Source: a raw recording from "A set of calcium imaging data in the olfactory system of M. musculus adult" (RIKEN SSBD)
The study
The dataset holds in vivo two-photon GCaMP recordings from sensory neuron cell bodies, their axon terminals in glomeruli, and mitral/tufted cells. It compares activity during nasal airflow (natural breathing, artificial sniffing or continuous flow) and during odors at several dilutions.

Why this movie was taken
It is one of a series of odor recordings, here phenethylamine 1:1000 (dilution inferred from the file name), in a tracheotomized living mouse with artificial sniffing, one cycle per 0.6 s (inferred). GCaMP3 reports calcium in mitral/tufted cells, inferred to be dendrites in glomeruli. Both panels show the same 509 x 509 µm field, 1.99 µm per pixel. Left: gray fluorescence, fixed contrast, lightly smoothed. Right: dF/F against the mean of 48-53 s, 4 µm blur; black no change, red +30%, yellow +80%, white +150% or more, blue -25%, cyan -50%. 88 frames, 0.429 s apart, 3-frame running mean, cover 39.9-77.3 s of an 81 s recording. Odor times are not recorded; onset near 55 s is inferred from signals in sampled trials of the series. There is no motion or bleaching correction, detector offset is not subtracted, and single sniffs cannot be resolved; flicker or banding may be aliasing.

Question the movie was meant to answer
Does mitral/tufted calcium fluorescence change around the inferred odor time, and if so where, when and in which direction?

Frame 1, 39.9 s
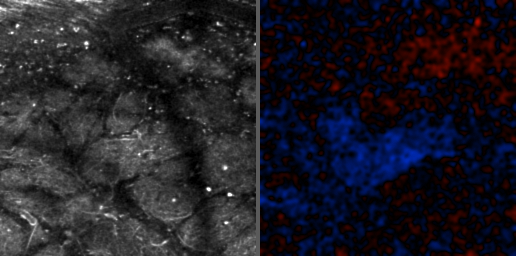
We are looking at the glomerular layer of a living mouse's olfactory bulb, where sensory axons meet the dendrites of mitral and tufted cells. Axons from sensory neurons sharing one receptor converge on one or a few glomeruli, so each works as a separate odor channel. There they release glutamate onto the tufts, whose calcium entry GCaMP3 reports, while periglomerular and short-axon cells inhibit and rescale the response. The rounded, fibrous territories are probably dendritic tufts packed into glomeruli; the dark seams between them are probably unlabelled periglomerular cells and vessels. Phenethylamine is a volatile amine known to activate trace amine-associated receptors, whose glomeruli lie in the dorsal bulb. The test is which channels it excites or suppresses on top of airflow-driven activity.

The inferred odor onset is still about 15 s away, yet the glomeruli are not uniform. A large central glomerulus and adjoining tissue sit modestly below their 48-53 s level, with a sharp border against the oval glomerulus beside it, which stays near baseline. A diffuse patch farther off is slightly above. Because the reference lies later, this means calcium there will rise before 48-53 s, not that it is inhibited now. Glomerulus-specific drive from sniffing is plausible, though aliased sniffs or slow tissue movement could contribute.

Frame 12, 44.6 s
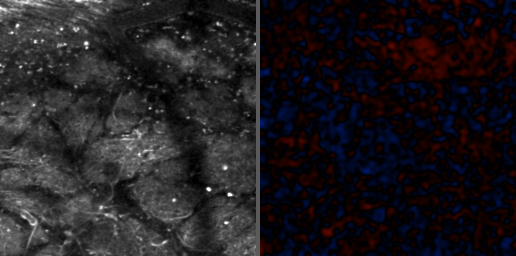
The mitral/tufted dendrites have settled close to their reference calcium level. The lower signal in the large central glomerulus and its neighbours was gone within about a second, and the tissue has since wavered weakly around baseline, sitting slightly below it now. That is too fast for slow drift, and the glomerular outlines have not visibly moved, so a brief lull in sniff-driven input or a sampling effect fits better.

The central glomerulus is slightly high at about 40.8, 42.5 and 43.8 s, whereas the distant diffuse patch tends to be higher between those times. Airflow is known to drive some glomeruli through mechanical sensitivity of sensory neurons or residual odors, so rhythmic input is plausible. However, 0.6 s sniffs sampled every 0.429 s would alias to about 1.5 s, close to this spacing, and scan timing could make regions appear out of step. This is probably the pre-odor noise floor, which any phenethylamine response must clearly exceed and outlast.

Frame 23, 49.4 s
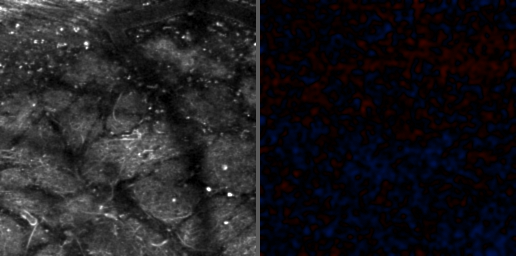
The mitral/tufted dendrites are still in their pre-odor state: no glomerulus holds a calcium rise or fall, and the tuft structure is unchanged. The diffuse distant patch is modestly high at 44.6 and 47.6 s and weakly so at 46.3 s. The central glomerulus and its neighbours instead rise at 45.5 and 46.8 s and dip in between. These reversals support the earlier suspicion of sniff-locked input aliased to roughly 1.5 s.

The alternation probably does not show glomeruli inhibiting one another. By 49.4 s the slight excess and deficit lie in broad bands crossing glomerular borders, as expected if different scan lines catch different sniff phases. A real rhythm in airflow-driven glutamate release could still underlie it, stronger in the patch, but this sampling cannot give its timing. The quieter map since 48.5 s is partly built in, because these frames belong to the reference, so it is not evidence of falling activity.

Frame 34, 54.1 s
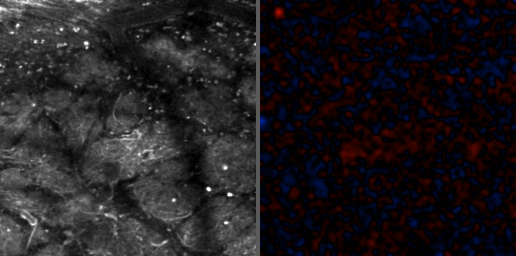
The mitral/tufted dendrites are still in their pre-odor state, with calcium wavering around baseline and no sustained rise or fall. The large central glomerulus is weakly high at about 49.8, 51.1, 52.8 and 54.1 s and low in between, by only 2-4% each way. That recurring interval of roughly 1.5 s is what 0.6 s sniffs would give at this frame rate, so sniff-locked input remains the simplest reading. The distant diffuse patch is slightly low at 53.2 s, and the tuft structure has not moved.

The dip at 52.4 s largely follows the central glomerulus's outline and spares the oval one beside it. A smaller neighbouring territory had dipped just before. So the banding noted at 49.4 s cannot be the whole explanation: some glomeruli probably carry stronger airflow-driven input, which the scan then samples at different sniff phases. Local inhibition could also shape it, but this timing cannot show that.

The rise at 54.1 s is no larger than earlier swings, so it is not yet evidence of a phenethylamine response.

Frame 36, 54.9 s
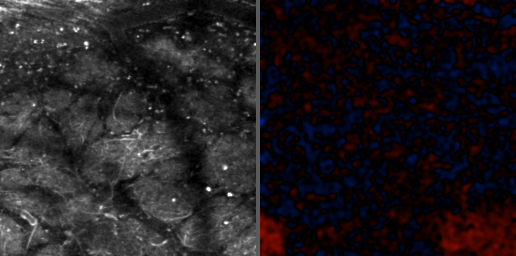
Mitral/tufted dendrites in two separate territories have begun a small calcium rise, probably the first phenethylamine response. A territory beyond the oval glomerulus was faintly high at 54.5 s, no more than in earlier swings. By 54.9 s it has reached roughly +7-12%, and a glomerulus in the opposite corner about +13-17%. Both now exceed their earlier swings of about 5% or less, while the tissue between them changes little and the tuft structure has not moved. That selectivity suggests that sensory axons to particular glomeruli are releasing more glutamate, opening calcium entry routes in the postsynaptic tufts.

The rise stops along a nearly straight front at the same scan height in both territories, cutting across the larger one. Input probably began partway through a scan, so only later lines caught it; this is not calcium spreading. Three-frame averaging blurs onset and dilutes amplitude, and one frame cannot show that the rise will last.

The central glomerulus's weak excess has faded, supporting the earlier caution that it was background fluctuation.

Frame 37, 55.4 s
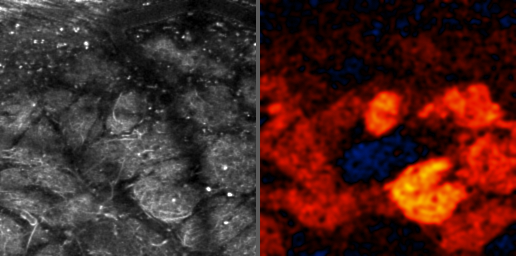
Mitral/tufted dendrites now respond in opposite directions: many glomeruli gain calcium while the large central one begins to lose it. The oval glomerulus bordering it averages about +50%, a smaller round one on its other side about +45%, and another across the dark seam about +30%. Their tufts also brighten in the raw fluorescence. This activity, missing from the same tissue 0.4 s ago, supports an input that began mid-scan. Phenethylamine has probably recruited many sensory channels, perhaps low-affinity ones too at this dose: in awake mice, low concentrations activate one dorsal glomerulus selectively, and higher ones recruit more amine-sensitive glomeruli (PMC6056506). The weaker rises elsewhere may include out-of-focus light.

The central glomerulus drops only to about -5%, nearly -10% in places, little more than its earlier swings, but the deficit keeps largely within its borders while its neighbours rise. Periglomerular, short-axon or granule-cell inhibition driven by those neighbours is plausible, but so is lost airflow-driven input, and it dipped before odor. Whether the drop lasts will help decide.

The first responders have parted. The territory beyond the oval glomerulus climbs to about +20%, while the far corner tip next to it slips to baseline and the opposite corner glomerulus stays near +15%.

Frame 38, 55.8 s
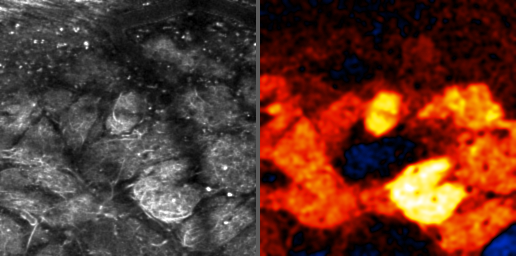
Phenethylamine-evoked excitation is strengthening within the same mitral/tufted channels. Calcium in the oval glomerulus has climbed to roughly +100-140%, with its tufts visibly brighter in raw fluorescence. The small round one reaches about +80-90%, and the broader territories toward the field edge about +40-60%. Strong and weak responders have roughly doubled while largely keeping their ranking, as expected if sensory axons share one onset but differ in glutamate drive. The three-frame average alone would turn an abrupt rise into such steps, and GCaMP3 is slow, so this ramp is not proof that input is still increasing. The opposite corner glomerulus, among the first to rise, is the exception: it stays near +15%.

The central glomerulus stays only about 5% below baseline without deepening as its neighbours double. Inhibition simply proportional to neighbouring excitation fits less well than slower inhibition or loss of a modest airflow-driven signal, but a deficit this small could still be a sniff-phase dip. A corner tip beyond the oval glomerulus has now fallen to about -10 to -15%, with a sharp border against excited tissue, so suppression also appears selective. Its persistence remains to be seen.

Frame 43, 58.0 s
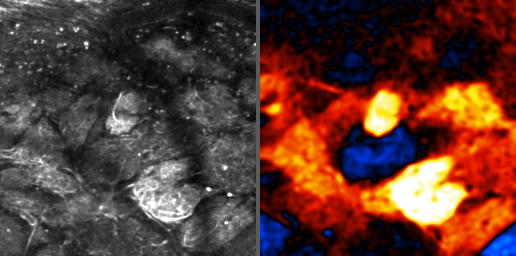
The odor response is sharpening: mitral/tufted dendrites in the strongest channels hold high calcium while weaker ones peak and fade, and suppression deepens. Much of the oval glomerulus reaches the +150% display ceiling by 56.2 s, so its true peak is hidden. The small round one nears +150% by 56.7 s and eases by 58.0 s, mainly in its upper half. Several broad territories peak around 56.2 s and then lose up to half their rise, while the one on the far side of the central glomerulus holds near +50%, so the earlier shared ranking no longer means a shared time course. Receptor adaptation, presynaptic inhibition of sensory terminals or local inhibition could cause this.

The central glomerulus sinks to about -12% on average and -20% at its core by 56.7 s, then holds, so its suppression was not yet complete at 55.8 s. The corner tip reaches nearly -30%. The opposite corner glomerulus, one of the first to rise, reverses to about -15%: its tufts received a brief excitation followed by suppression. These deficits outlast the 1.5 s alias, supporting real suppression. Interneuron inhibition is one candidate, but in other work suppressed mitral/tufted calcium nearly always came with reduced glutamate input (PMC8059884), so lost sensory drive is at least as plausible.

A thin process beyond the tufts also gains calcium, probably a mitral/tufted dendrite.

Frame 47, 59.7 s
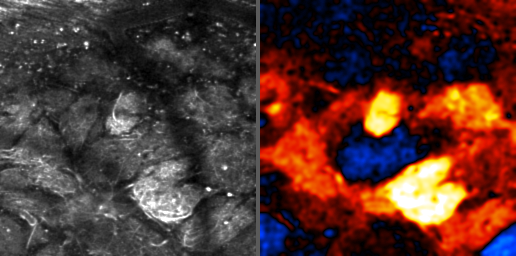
Phenethylamine-evoked activity has passed its peak in most channels, and mitral/tufted calcium is now declining gradually. The small round glomerulus eases from near the display ceiling to about +95% in its upper half and +120% in its lower half, the one across the dark seam slips to about +60%, and the broad territories dim too. The oval glomerulus still averages about +130%, but the part of it at the ceiling has more than halved since 58.0 s. GCaMP3 usually decays within about a second once calcium entry stops, so this slow, partial fall suggests continuing but weaker drive rather than odor offset. Receptor adaptation or growing presynaptic inhibition are candidates. Within the glomerulus across the seam, small spots outlast their surroundings, perhaps tufts of different cells.

The central glomerulus stays suppressed, no deeper than before, while its below-baseline zone widens slightly and weak distant deficits spread. Fading out-of-focus light from excited neighbours could unmask such edges, so wider inhibition is not certain. Suppression holding while excitation wanes again argues against inhibition simply proportional to it.

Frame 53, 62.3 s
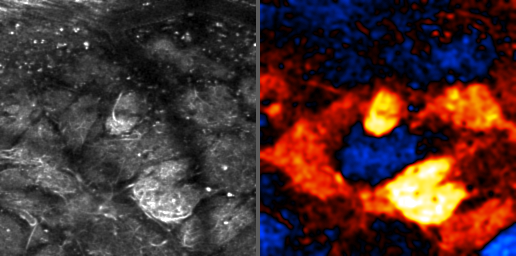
Phenethylamine-evoked excitation is still winding down slowly, with no sign of abrupt odor offset. Mitral/tufted calcium in the small round glomerulus slips to about +75% in its upper half but holds near +115% in its lower half, and the one across the seam eases to about +50%. The oval glomerulus stays above +100%, with little of it at the ceiling. Weakly driven tissue between the last two sinks to about +10% by 62.3 s, having lost most of its rise. Out-of-focus light from the oval glomerulus alone should fade in proportion, so weak local drive is probably waning too, as adaptation or presynaptic inhibition would produce.

The central glomerulus holds near -13%, about -20% at its core, so its suppression is sustained through the decline. The corner tip stays near -30% and the opposite corner near -15%. Distant deficits broaden, and the diffuse patch's faint excess disappears. Spreading inhibition is possible, but bleaching or focus drift could add a small fall there.

The bright spots across the seam keep their positions, supporting separate tufts with unequal drive over transient noise.

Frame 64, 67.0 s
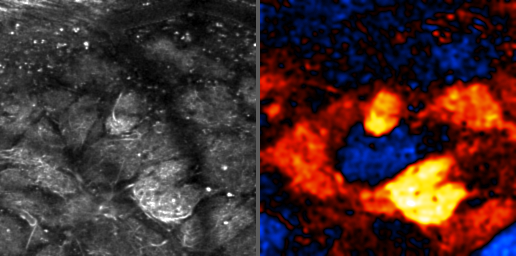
Phenethylamine-evoked drive persists about 12 s after the inferred onset, with mitral/tufted dendrites settling onto a slowly sagging plateau. The oval glomerulus still averages about +100%, with almost none of it at the display ceiling. The small round glomerulus falls to about +60% in its upper half and +90% in its lower half, and the one across the dark seam eases to about +45%. This creep is much slower than the initial rise and too slow for GCaMP3 decay alone, so glutamate input probably continues while weakening. Adaptation and presynaptic inhibition remain candidates, as does gradual depletion of odor vapor at its source, which this movie cannot exclude.

One channel moves the other way: a glomerulus cut by the field edge has crept up from about +10% early in the response to +20-25%. Slowly facilitating input or slow release from inhibition could do this; in other work glutamate drive to some glomeruli also builds over repeated sniffs (PMC8059884).

The central glomerulus stays near -12%, and the corner tip beyond the oval one stays about twice as suppressed. Tonic interneuron inhibition or sustained loss of airflow-driven input would fit. The distant deficits now waver without clearly deepening, which weakens the earlier idea of spreading inhibition and gives no sign of progressive bleaching there.

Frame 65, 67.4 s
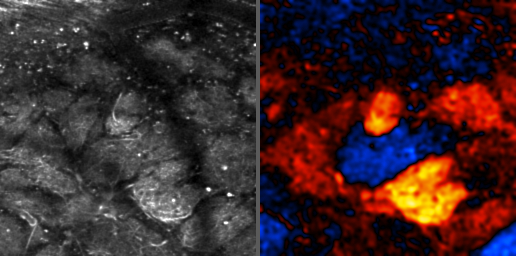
Mitral/tufted dendrites in all the main excited channels lose calcium together, in a step much faster than the preceding sag. Within 0.4 s the oval glomerulus falls from about +100% to +65%, the small round one to about +45-60%, and the one across the dark seam to about +30%. The broad territory on the other side of the central glomerulus drops to about +17%. A shared fall across channels suggests that their common sensory drive has weakened, perhaps because odor delivery has ended. GCaMP3 decay and three-frame averaging would blur an abrupt stop. One step could still be a sniff-phase dip, so continued decline is needed to call this offset.

The edge glomerulus that had been creeping up stays near +20%, so it does not share this loss. The central glomerulus does not recover; it deepens slightly, to about -15% and near -25% at its core, and its deficit extends closer to the seam. Inhibition outlasting excitation would fit, but so would less stray light from fading neighbours. The distant deficits do not deepen consistently, so a field-wide brightness loss is unlikely.

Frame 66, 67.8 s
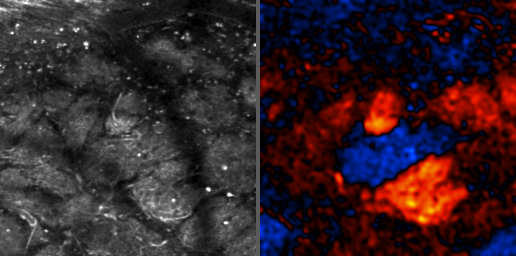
Phenethylamine-evoked drive is collapsing across channels: a second successive drop in mitral/tufted calcium makes odor offset much more likely than a single sniff-phase dip. The oval glomerulus falls to about +40%, with no patch near its earlier peak, and the broad territory on the other side of the central glomerulus sinks to about +7%. The small round glomerulus drops to about +30% in its upper half and +50% in its lower half, while the one across the seam eases to about +20%. Stopped glutamate release followed by calcium clearance and GCaMP3 unbinding would explain this pace. A small process bordering the central glomerulus stays near +45%, so some dendrites probably clear calcium more slowly or still receive input.

The central glomerulus remains near -14%. It has not deepened as its neighbours dim, weakening the stray-light explanation for the last step. The corner tip beyond the oval one is half as suppressed as a moment ago, so it is beginning to recover, while the opposite corner glomerulus stays near -13%.

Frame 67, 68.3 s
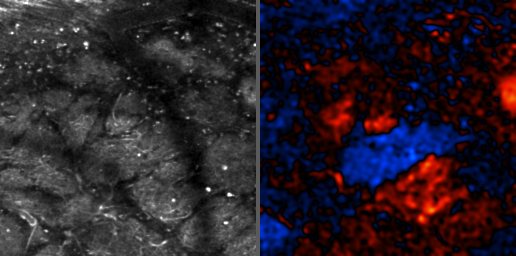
Phenethylamine-evoked excitation has now fallen for a third successive step, making offset of the sensory drive the best reading. Mitral/tufted calcium in the oval glomerulus halves again to about +20%, the small round one keeps only a lower rim near +25%, and the one across the seam is almost at baseline. The oval glomerulus empties unevenly, leaving strands and spots near +40%, with one reaching about +60%, probably individual dendrites that were more strongly loaded or clear calcium more slowly.

Two territories do not follow: the edge glomerulus has climbed from about +20% to nearly +40% since 67.4 s, and one beside the small round glomerulus stays near +15%. Lingering input or release from inhibition could explain this; sniff phase is less likely for the edge glomerulus, which has gained in two successive steps.

The central glomerulus stays near -14%, so its suppression is outlasting its neighbours' excitation. That favors slow inhibition or airflow-driven input that has not yet returned. The corner tip beyond the oval one is now close to baseline while the opposite corner glomerulus has not moved from about -13%, so suppressed channels recover at different rates.

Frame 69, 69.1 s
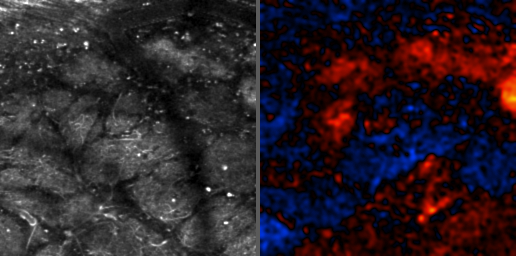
Phenethylamine's effect is ending in the central circuit while a second set of mitral/tufted channels gains calcium. The oval glomerulus now keeps mainly a few strands and spots near +30-50%, and the small round one's lower rim fades to about +7%, as expected once glutamate release stops and calcium clears. The central glomerulus recovers over both steps, from about -14% to -7%, so its suppression briefly outlasted its neighbours' main decline. Waning inhibition or returning airflow-driven input would fit.

The edge glomerulus that was climbing reaches about +50%, and the distant diffuse patch with nearby territories rises to about +15%, brightening slightly in raw fluorescence too. Rebound after inhibition, slowly clearing odor reaching sensitive receptors, or restored airflow drive could explain this off-phase rise. Because the weaker part forms a broad band across scan lines, sniff phase could contribute, so persistence matters.

Tissue beyond the seam slips weakly below baseline and the opposite corner glomerulus stays near -13%, so the return is uneven.

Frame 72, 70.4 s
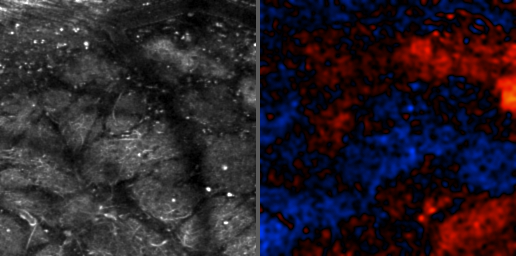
Mitral/tufted dendrites are not simply returning to rest: after odor offset, some tufts rise again and some excited ones undershoot. The territory beyond the oval glomerulus, which was excited during odor, had fallen to about +8%, then rises to +18% at 69.6 s and +16% at 70.4 s. The corner tip next to it, which was suppressed during odor, also overshoots weakly, to about +14% and then +8%. The excess stops sharply at the weaker territory across the seam, which was excited by odor and now sits near -8%; the stronger glomerulus on that side has settled at baseline.

Release from inhibition or returning airflow drive could explain the overshoot; lingering interneuron inhibition or adapted sensory input could explain the undershoot. Three-frame averaging can stretch one sniff-phase peak across this interval, so a lasting rebound is not established.

The suppressed channels are diverging: the tip has overshot, the central glomerulus stays about 5% below baseline without further clear recovery, and the opposite corner glomerulus is still near -14%. The oval one nears baseline, leaving a few slow-clearing spots. The edge glomerulus eases slightly to about +45% and the diffuse patch holds, favoring a sustained off-phase rise there, while nearby territories fade.

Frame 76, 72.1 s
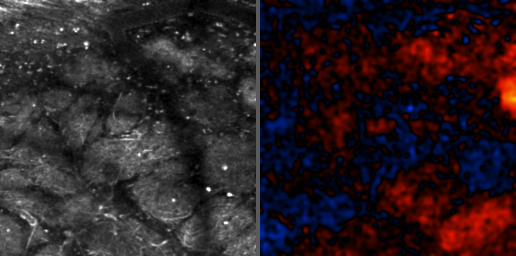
Mitral/tufted dendrites in the territory beyond the oval glomerulus sustain their post-odor rise, which reaches about +24% at 71.3 s and remains near +19% at 72.1 s. Having lasted about 2.5 s, it outlives one 1.5 s alias peak even after averaging, so a real second activation of this odor-excited channel is now better supported. Renewed sensory drive or release from inhibition still both fit. The neighbouring corner tip, suppressed during odor, remains weakly high at about +7-13%.

The central glomerulus resumes recovering, mostly by 70.9 s, and is now only slightly below baseline. The opposite corner glomerulus, held near -14% since odor began, at last starts to recover, reaching about -9%. The weaker territory across the seam eases from -8% to -5%, so its undershoot is still present, perhaps through lingering inhibition or adapted sensory input.

In the oval glomerulus, the slow-clearing spots fade into a broader weak rise of about +7%, and the small round one's lower half regains about +11%. These exceed the swings of 1-2% that the same tissue showed before odor, so they look like renewed input rather than leftover odor calcium. The edge glomerulus remains near +50%, confirming a prolonged off-phase response there.

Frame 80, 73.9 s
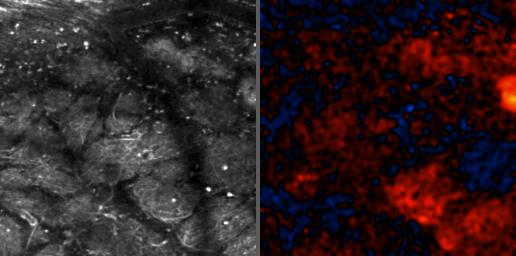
Mitral/tufted dendrites in the oval glomerulus, the strongest odor responder, are gaining calcium again several seconds after their main response decayed. They climb from about +7% to +14-17% by 73.0-73.4 s and hold there at 73.9 s, with a small spot on the lower rim near +40%. This is well beyond their pre-odor swings, so renewed drive is better supported than it was at 72.1 s. Returning airflow input, residual phenethylamine or release from inhibition could supply it. The two territories across the seam, also excited by odor, stay near baseline or about 4% below it, which argues against a uniform second odor exposure.

The opposite corner glomerulus completes its recovery, from about -9% to baseline, some 5-6 s after odor offset. It is the slowest of the suppressed channels, so their inhibition or lost input is not released by one common event. The rise beyond the oval glomerulus peaks again near 72.6 s and eases to about +16% while the oval one stays high, though sniff phase could contribute to the offset in timing. The central glomerulus dips very weakly at 73.4 s and returns near baseline, so its recovery is almost complete but still fluctuating. The edge glomerulus remains near +45%.

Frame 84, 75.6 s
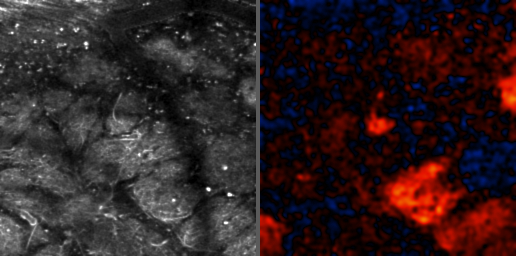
Two of the strongest odor responders are being driven again. Calcium in the oval glomerulus' mitral/tufted dendrites climbs steadily to about +25%, with rim spots near +40-50%. From 74.7 s, the lower half of the small round one also rises, to about +30%, and the thin process leading from it follows, reaching about +25% by 75.6 s, so this signal probably belongs to one or a few cells. The progressive rise outlasts a 1.5 s alias, unlike the fluctuations in the territory beyond the oval glomerulus, which peaks near 74.3 s and then dips.

The weaker territory across the seam stays about 4% below baseline and the stronger one near baseline. I took their silence as evidence against renewed uniform odor exposure, but a trace of phenethylamine could recruit only the most sensitive channels. Restored airflow drive or recovery from adaptation remain possible.

The opposite corner glomerulus, suppressed during odor, now overshoots to about +15%, while the diffuse patch fades and the edge glomerulus eases to about +40%. The central glomerulus stays close to baseline, so its suppression has largely ended.

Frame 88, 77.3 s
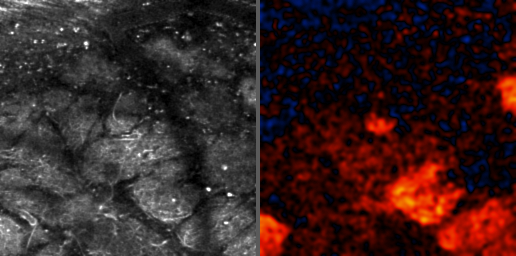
Mitral/tufted dendrites in the oval glomerulus are still under renewed drive about 10 s after the apparent odor offset. Their calcium climbs to roughly +35% by 76.4 s, with rim spots near +60-70%, then levels off. The lower half of the small round glomerulus holds near +30%, but its thin process dims slightly. The opposite corner glomerulus, suppressed during odor, strengthens to about +25-30%, and the edge one stays near +45%.

The territory beyond the oval glomerulus dips to about +13% near 76.4 s and regains about +25% by 77.3 s, so my reading of a waning rise was premature: its excess fluctuates but persists.

The weaker territory across the seam loses its undershoot, as fading inhibition or recovery from adaptation would produce. The central glomerulus moves from baseline to about +10%, but within a band crossing several glomeruli, so sniff phase may contribute; the last time point is also noisier and probably averages fewer scans.

The circuit has not returned to its pre-odor state when the movie ends. Residual phenethylamine, restored airflow drive and altered inhibition remain unresolved.

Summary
Each glomerulus pools sensory axons that share an odorant receptor. Their glutamate drives mitral/tufted tufts, while local interneurons inhibit and rescale the output. Until about 54 s, tuft calcium only wavered by a few percent with a 1.5 s rhythm, as expected from airflow-driven input sampled at changing sniff phases. Small selective rises began at 54.9 s. By 55.4 s the oval, small round and several broader glomeruli were excited while the large central one began to fall. Much of the oval glomerulus reached the +150% display ceiling by 56.2 s. Weaker channels peaked and faded, and excitation then sagged slowly to 67.0 s, consistent with adaptation, presynaptic inhibition or falling odor concentration. The central glomerulus meanwhile stayed near -12%, about -20% at its core, a corner tip beyond the oval one near -28%, and the opposite corner glomerulus, after a brief early rise, near -15%. From 67.4 s the main excited channels dropped together within about 2 s, probably because odor ended. The tip recovered by 68.3 s, the central glomerulus mostly between 68.7 and 71 s, and the opposite corner only by about 73-74 s. An edge glomerulus rose to about +45-50%, the excited territory beyond the oval one rose again to about +20%, and the oval one climbed to about +35%, so the circuit had not returned to its pre-odor state by 77.3 s.

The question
Yes: mitral/tufted calcium changes around the inferred odor time, in both directions and in a glomerulus-specific pattern. The movie answers this clearly for where, when and which way. Excitation appears at 54.9-55.8 s, the central deficit is established by 56.7 s, the 67.0 s frame shows both signs sustained, and 67.4-69.1 s shows the decline. These changes exceed the pre-odor swings of about 6% or less and outlast the 1.5 s alias. Two other phenethylamine trials of the same field show closely similar maps, the same onset and offset to within about 0.5 s, and the same late rises. The answer is only partial on cause and size: odor times are unrecorded, there is no blank, the oval peak is clipped, and an unsubtracted detector offset may shrink percentage changes.

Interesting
1. Suppressed channels recover at very different times: about 1 s after offset for the corner tip, 2-3 s for the central glomerulus, and 5-6 s for the opposite corner, which then overshoots to about +25-30%. The order recurs in the other two trials. This could be interneuron inhibition released at different rates, or lost and restored airflow drive; elsewhere, suppressed mitral/tufted calcium nearly always accompanied reduced glutamate (PMC8059884), which favors lost input. I am confident of the time course but not the cause. Blocking GABA receptors, pausing airflow and imaging sensory terminals in the same glomeruli would separate these.

2. The edge glomerulus creeps up during odor but responds mainly after offset (67.8-77.3 s), and the oval one rises again from about 72 s. Clearing odor at low concentration, or off-phase rebound, could do this. Both rises recur in the two other trials, so they are not chance drift, but without a blank odor causation is only likely. Blanks, a photoionization detector and lower dilutions would test it.

3. The lower half of the small round glomerulus keeps more calcium during odor and reactivates without the upper half (75-77 s), with its thin process briefly joining. One or a few cells may receive stronger drive or clear calcium slowly. The pattern is fairly secure; its cellular origin is a guess. Sparse labelling with faster imaging could resolve it.

